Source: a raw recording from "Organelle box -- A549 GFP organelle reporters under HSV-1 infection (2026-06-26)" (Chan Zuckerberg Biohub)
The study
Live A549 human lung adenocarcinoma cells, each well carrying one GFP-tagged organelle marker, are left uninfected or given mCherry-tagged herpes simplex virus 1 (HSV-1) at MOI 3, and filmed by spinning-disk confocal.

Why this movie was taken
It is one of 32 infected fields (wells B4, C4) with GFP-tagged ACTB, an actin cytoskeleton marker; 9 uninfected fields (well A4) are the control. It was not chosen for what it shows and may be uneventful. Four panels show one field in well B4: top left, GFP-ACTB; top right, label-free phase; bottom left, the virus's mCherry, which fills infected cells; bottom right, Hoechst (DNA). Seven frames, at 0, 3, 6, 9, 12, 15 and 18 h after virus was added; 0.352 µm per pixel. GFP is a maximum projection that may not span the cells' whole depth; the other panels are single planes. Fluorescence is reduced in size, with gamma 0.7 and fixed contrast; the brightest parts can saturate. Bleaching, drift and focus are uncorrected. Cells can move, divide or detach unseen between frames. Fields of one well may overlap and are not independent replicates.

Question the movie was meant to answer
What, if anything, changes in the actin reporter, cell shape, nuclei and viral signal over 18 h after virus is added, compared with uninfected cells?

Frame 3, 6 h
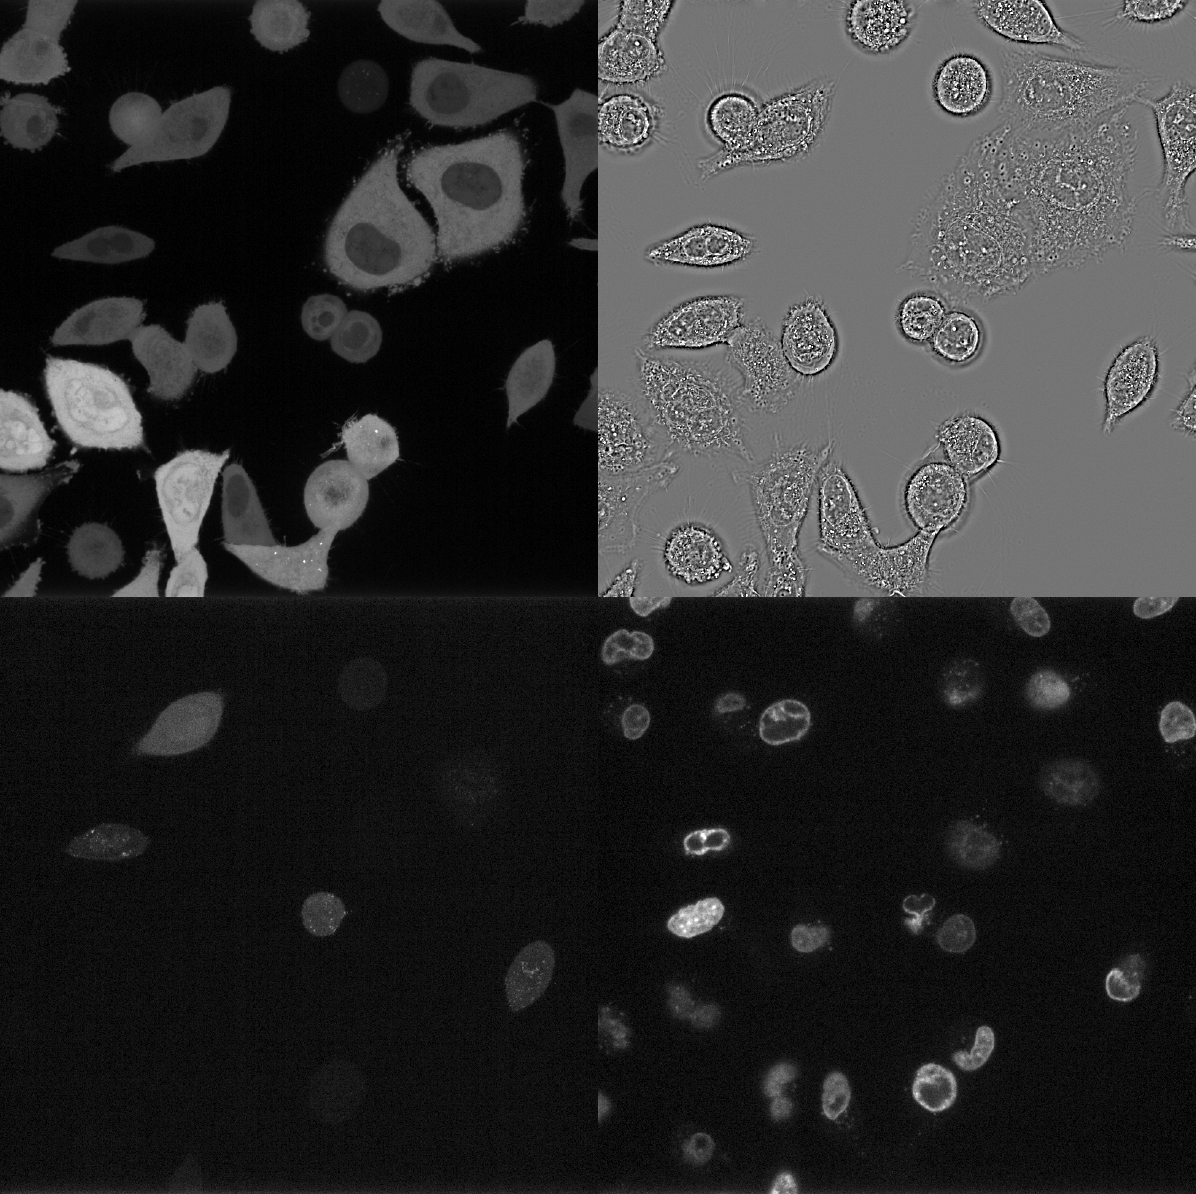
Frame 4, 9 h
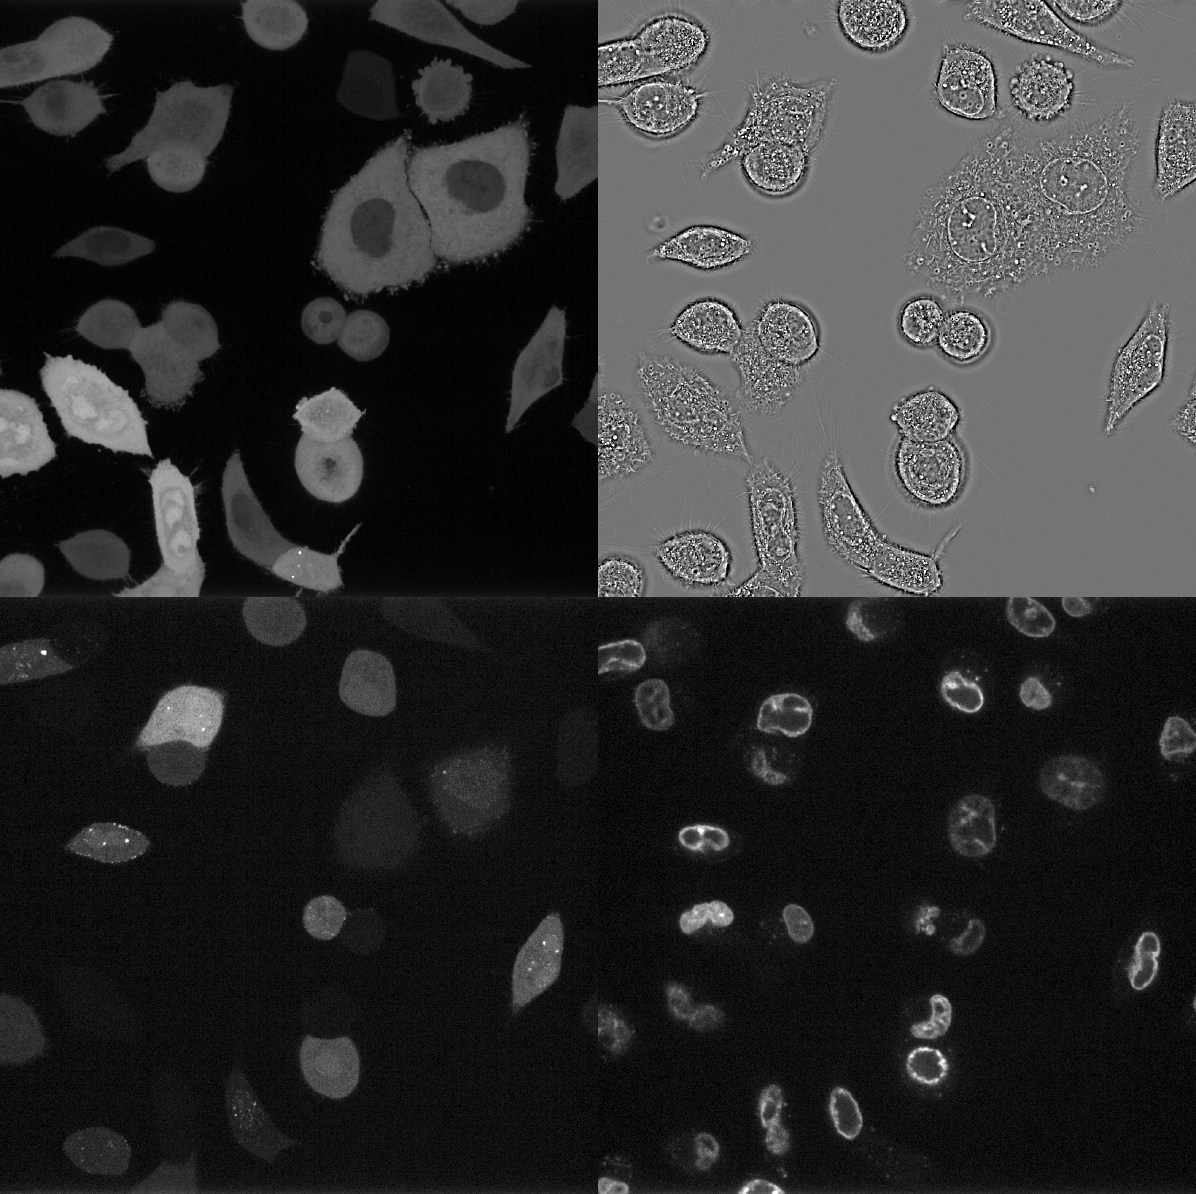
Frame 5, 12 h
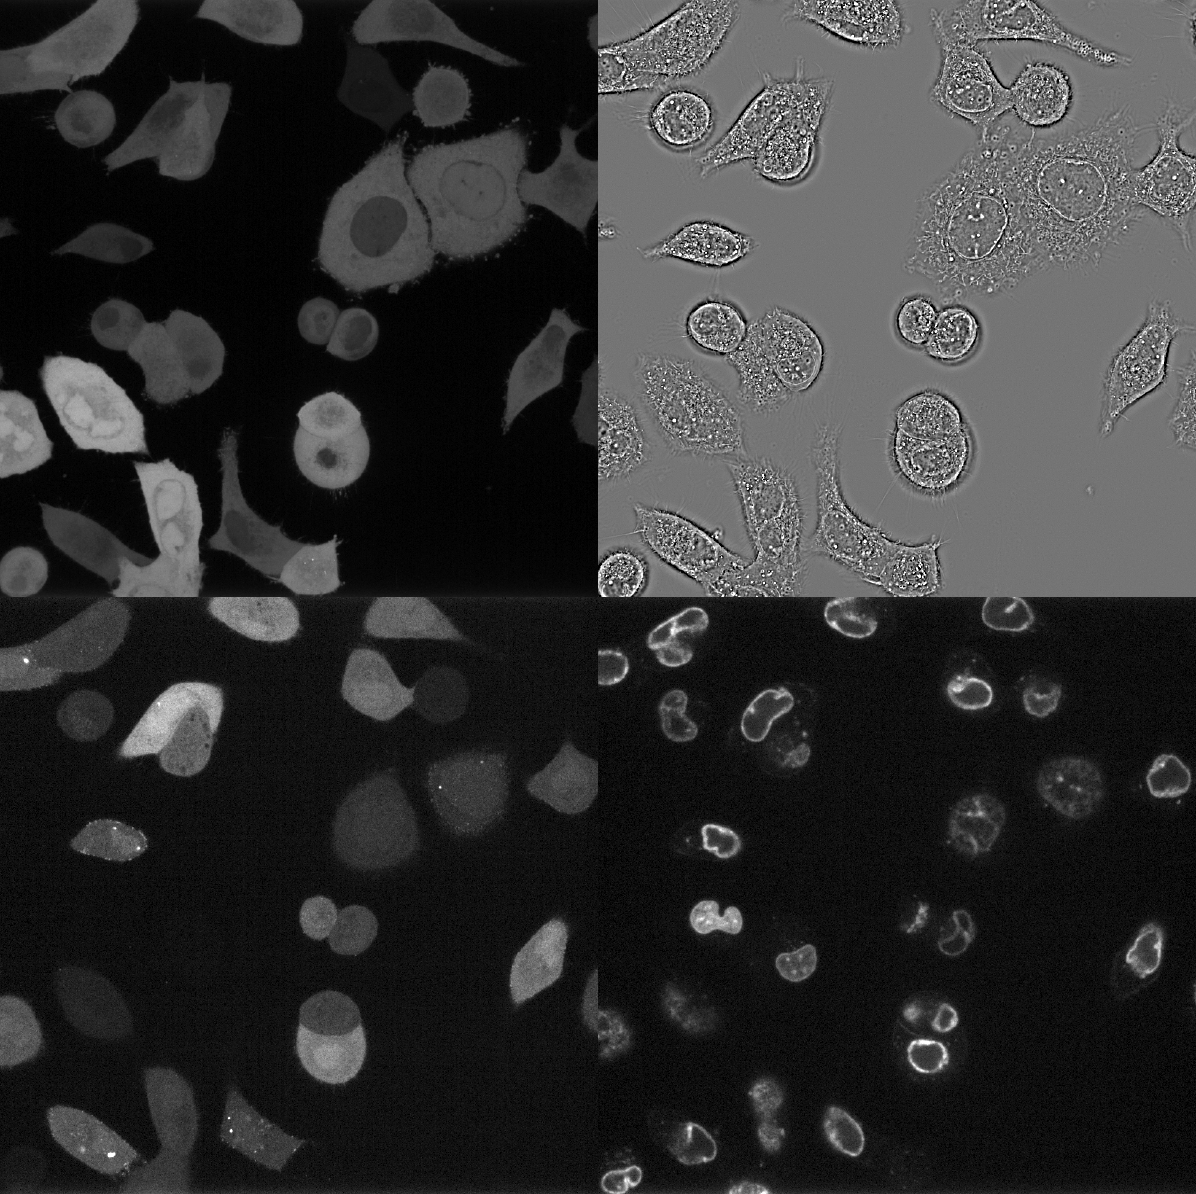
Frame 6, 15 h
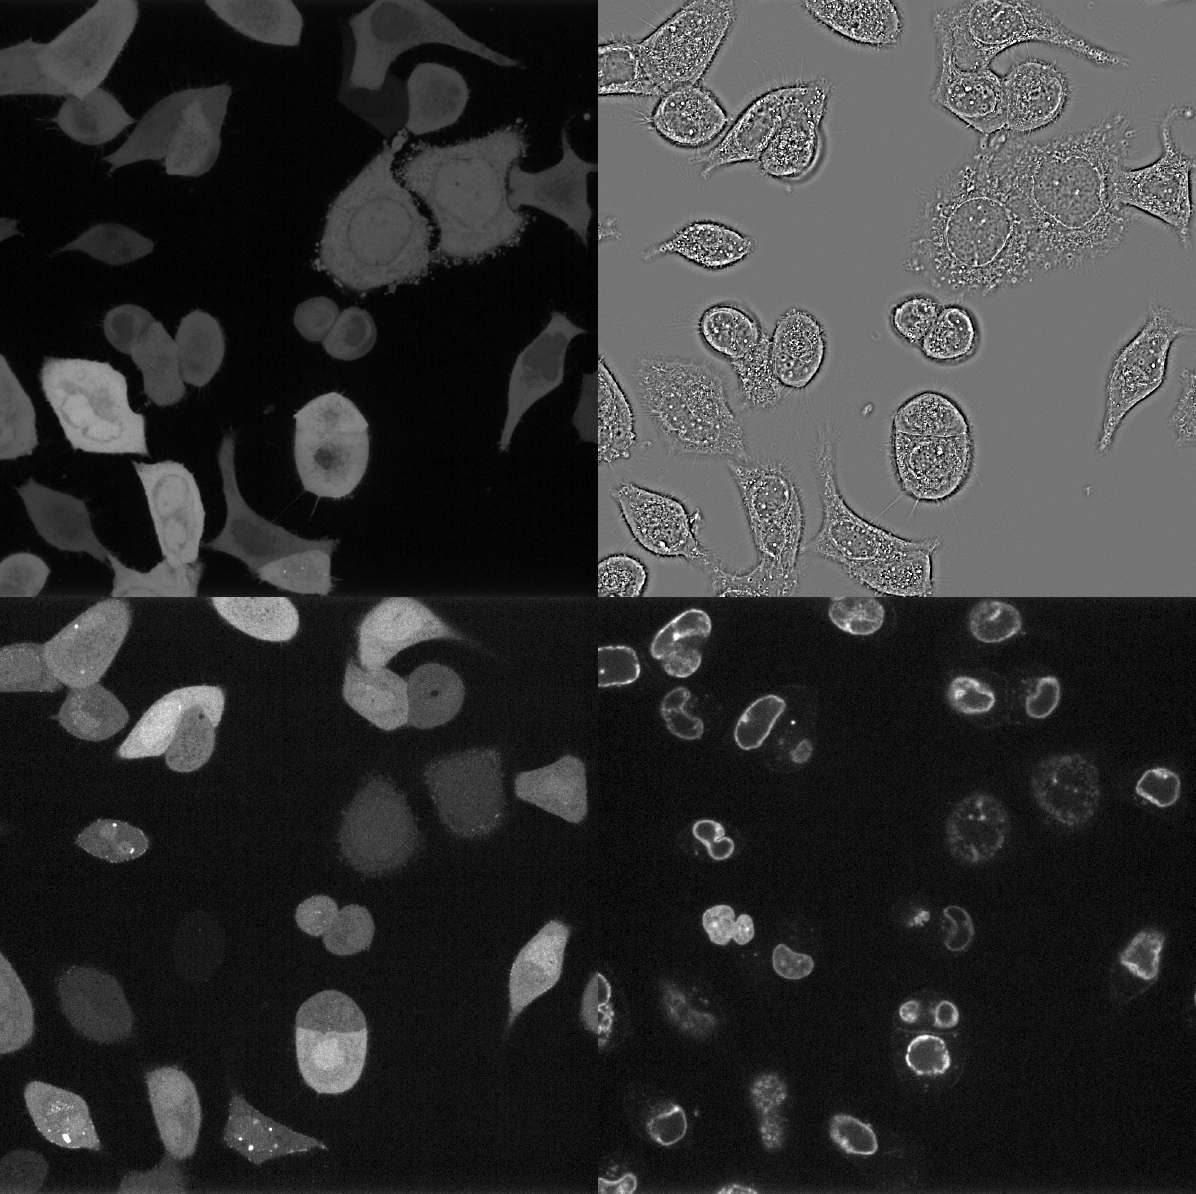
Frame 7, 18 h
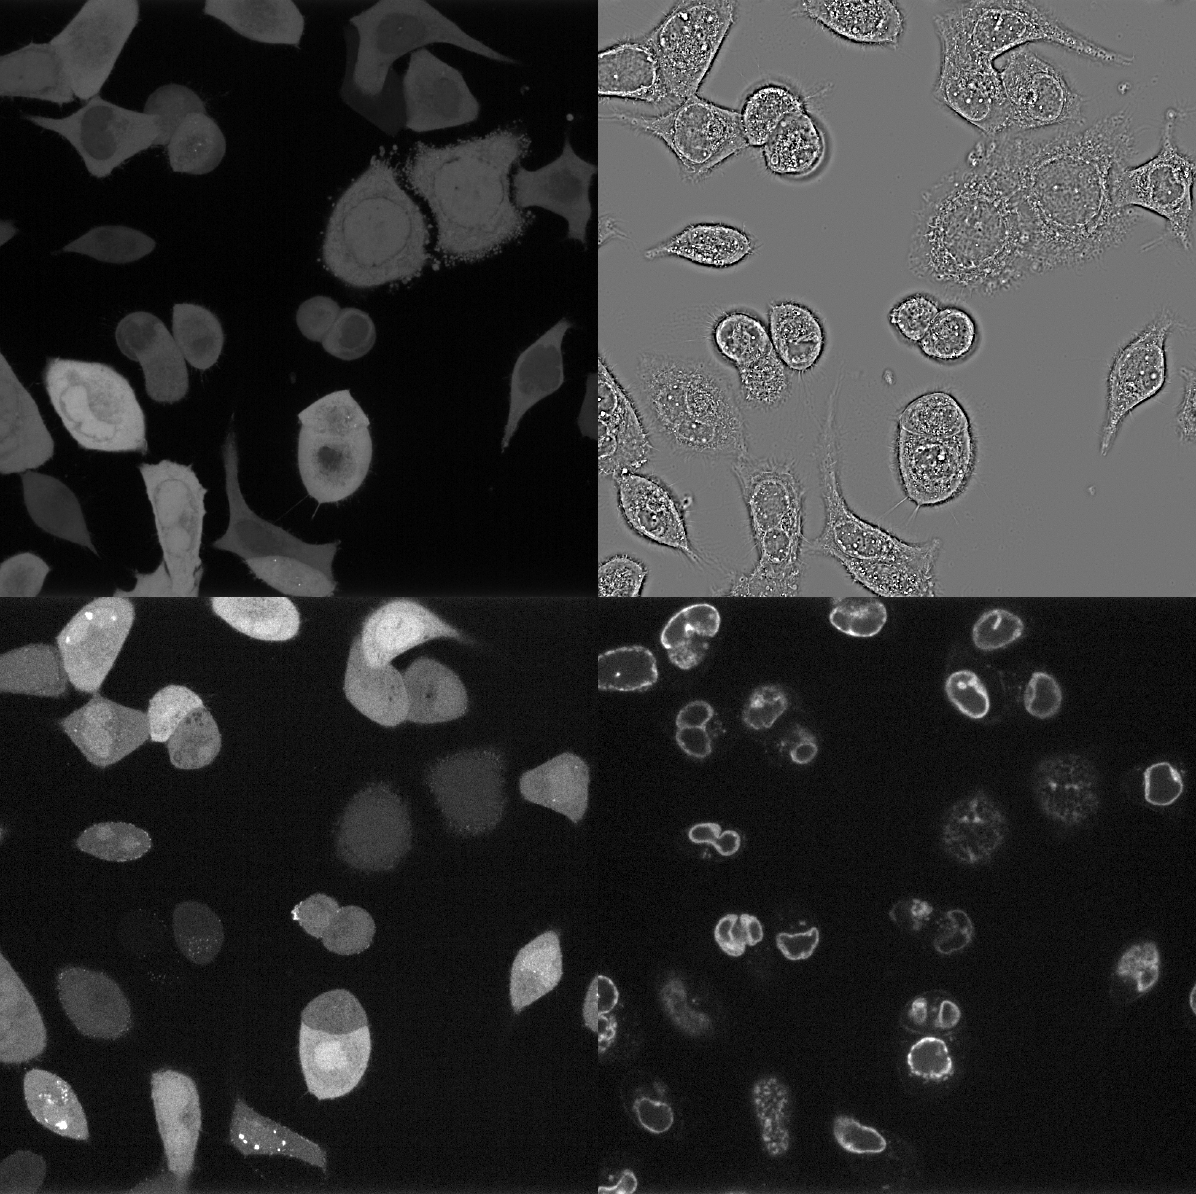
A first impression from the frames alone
Nuclear exclusion of GFP-ACTB collapses in one flat cell and about 3 h later in its partner, without rounding. Seen: the first cell's nucleus fills to the level of its dimming cytoplasm by 12 h, while its partner's nucleus stays dark until 15 h. The nuclei swell, a thin dark nuclear outline remains, edges break into beads, and DNA stays speckled. mCherry stays low and stops rising. Known: HSV-1 can dilate nuclear pores and impair the envelope. Inference: the envelope or nuclear transport fails in cells that stay flat, so cytoplasm stacked over the nucleus is a poor explanation. The fall in cytoplasmic signal suggests redistribution or loss of the soluble pool. Slow death, energy failure blocking actin export, or abortive infection could each produce this, and the lag between touching cells could be coincidence or a passed signal. Only two cells show it.

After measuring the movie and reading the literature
Actin floods the nucleus in some infected cells
In three flat herpes-infected cells (two touching cells here and one in another well), the nucleus, which had kept the actin reporter largely out, appeared filled to the level of the cytoplasm one 3-hour frame later, while its outline stayed visible and the cell stayed spread.

Cause is untested here: there is no z-stack, inert reporter or membrane dye. What is seen is a change in three flat infected cells, found in 2 of 4 infected movies; two of the three touch each other.

GFP-actin is normally low over the nucleus. In the right main cell the ratio to cytoplasm is 0.33-0.42 for 9 h and 0.98 at 12 h; in the left it is 0.37-0.53 for 12 h and 1.06 at 15 h (repeated). A C4_8 cell goes 0.60, 0.63, 1.00 at 12, 15 and 18 h, with an outline in GFP and phase. Frames are 3 h apart, so "abrupt" means within one interval. The first reader's observation holds, but most nuclear swelling before the fill precedes it, and beaded margins appear earlier and elsewhere.

Could the maximum projection have made it? In rounded cells, yes: 8 of 19 infected measurements at 18 h exceed 0.9, nearly all without a clear dark rim. For the three cells it is less likely. They are flat, an outline appears, and in the main pair nuclear texture matching Hoechst persists or strengthens at filling (right -0.57 to -0.69, left -0.10 to -0.52) instead of being covered. That test is imperfect, since the right nucleus showed the pattern before filling. Excerpting at one frame per 3 h hides intermediate steps. With the rim criterion, hits are 3 of 67 infected measurements at 9-18 h and 0 of 182 uninfected; these repeat cells, the survey undercounts, and controls lack dying or rounded cells.

The mechanism is inferred. Passive passage is efficient only below 20-40 kDa, so mixing of a roughly 70 kDa fusion suggests a leaky nucleus or failed export. The nearest opened paper shows HSV-1 dilating pores and impairing the envelope by electron microscopy; dying cells also leak. Death is a serious upstream candidate: in the main pair mCherry stalls while other infected areas double, and summed GFP drops 29-35% over 9-18 h, beyond the 0-2% fall of uninfected medians. In C4_8, nuclear mCherry rises but cytoplasmic mCherry falls. Partial leakage from the cells is not excluded. The lag in the touching pair is uninformative, and the C4_8 neighbour did not switch.

No paper accompanies the data. What remains new is the live timing of lost actin exclusion in three cells; a recalled pore-gating study could not be found. The archive's full GFP stacks could settle location.

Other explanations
1. Slow death or energy failure as the upstream cause, about 50% (compatible with the leak reading). For: mCherry plateau in 2 of 3 cells, GFP totals down 29-35% over 9-18 h and mCherry down 16-18% over 15-18 h, denser beads, blurred envelope at 18 h; early apoptosis can admit 104 kDa protein. Against: cells remain spread and retain much signal. In the C4_8 cell nuclear mCherry rises 374 to 466 across its interval, but cytoplasmic mCherry falls 258 to 224, so this cell does not rule death out.
2. Failed actin export (exportin-6) with an intact envelope, about 20%. For: exportin-6 transports actin (abstract). Against: levels settle near equality, 1.0-1.14, though slow accumulation could stop there.
3. Cytoplasm above or below the nucleus in the maximum projection, about 10% for these three cells. It is a real confounder elsewhere: N/C above 0.9 occurs in 5 of 21 nuclei already at 3 h in B4_2, and in 7 of 18, 6 of 16 and 8 of 19 infected measurements at 12, 15 and 18 h, nearly all without a rim hit. Against: flat cells, dark outline, persisting nuclear texture.
4. Mitotic envelope breakdown, below 3%: no condensed chromosomes or division.
5. Focus, bleaching or display, below 2%: left and right differ in the same 12 h frame.
6. Signal between touching cells: cannot tell. The touching neighbour in C4_8 did not switch (0.71, 0.68).

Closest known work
Nearest opened: PMC6584977 (passages): HSV-1 in Vero cells by electron microscopy at up to 24 h; dilated pores and impaired envelope, promoted by Us3. Same: virus, nuclear barrier, late timing. Different: fixed cells, no actin or protein exclusion in the passages read, no single-cell timing.
PMC7184752 (opened, passages): review; apoptosis increases envelope permeability, including early influx of 104 kDa protein. Different: not HSV-1, not actin.
PMC3814595 (opened, passages): review; pore limit of 20-40 kDa and viruses, including herpesviruses, disrupting transport. No such live event in the passages read.
PMC6694222 (abstract only): RASSF1A and exportin-6 control nuclear actin; no infection.
PMC4999551 (abstract only): nuclear F-actin in cytomegalovirus infection; filaments.
PMC5378911 (abstract only): gaps in marginalised chromatin in HSV-1 nuclei.
Recalled, not found: Hofemeister and O'Hare, 2008, on pore composition and gating in HSV-infected cells; the title search did not return it, and it may already address permeability.
Left as new: only the live, single-cell timing of lost actin exclusion, in three cells.

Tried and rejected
Automatic survey: it finds the right cell at 12 h, the left at 15 h and the C4_8 cell at 18 h, but reports neither main cell at its later filled frames, so it undercounts. It gives no reliable frequency per cell.
Texture test: the right nucleus already had r=-0.34 to -0.57 at 3-9 h and single shifts reached -0.46, so negative r alone does not prove filling; only its persistence or rise argues against overlying cytoplasm.
Watershed cell masks failed in most frames and were discarded; a check used hand-guided cuts whose right border varies by frame, so areas and sums are approximate. Projected area falls about 21% in both cells over 9-18 h: they stay spread but may retract.
Mass balance: right GFP falls 26% over 9-12 h; left falls 13% then without switching and 8% across its own switch. A maximum projection is not a volume, so leak is neither shown nor excluded.
Not counted: bright lower-left cells of the main movie, filled and outlined from 3 h, and a multinucleate C4_8 cell from 6 h: thick or irregular, onset unseen. C4_1 cell at panel (315,535): dark nucleus at 9 h, near cytoplasmic level by 18 h, marginated DNA, unmeasured.
No test remains available within the call limit.

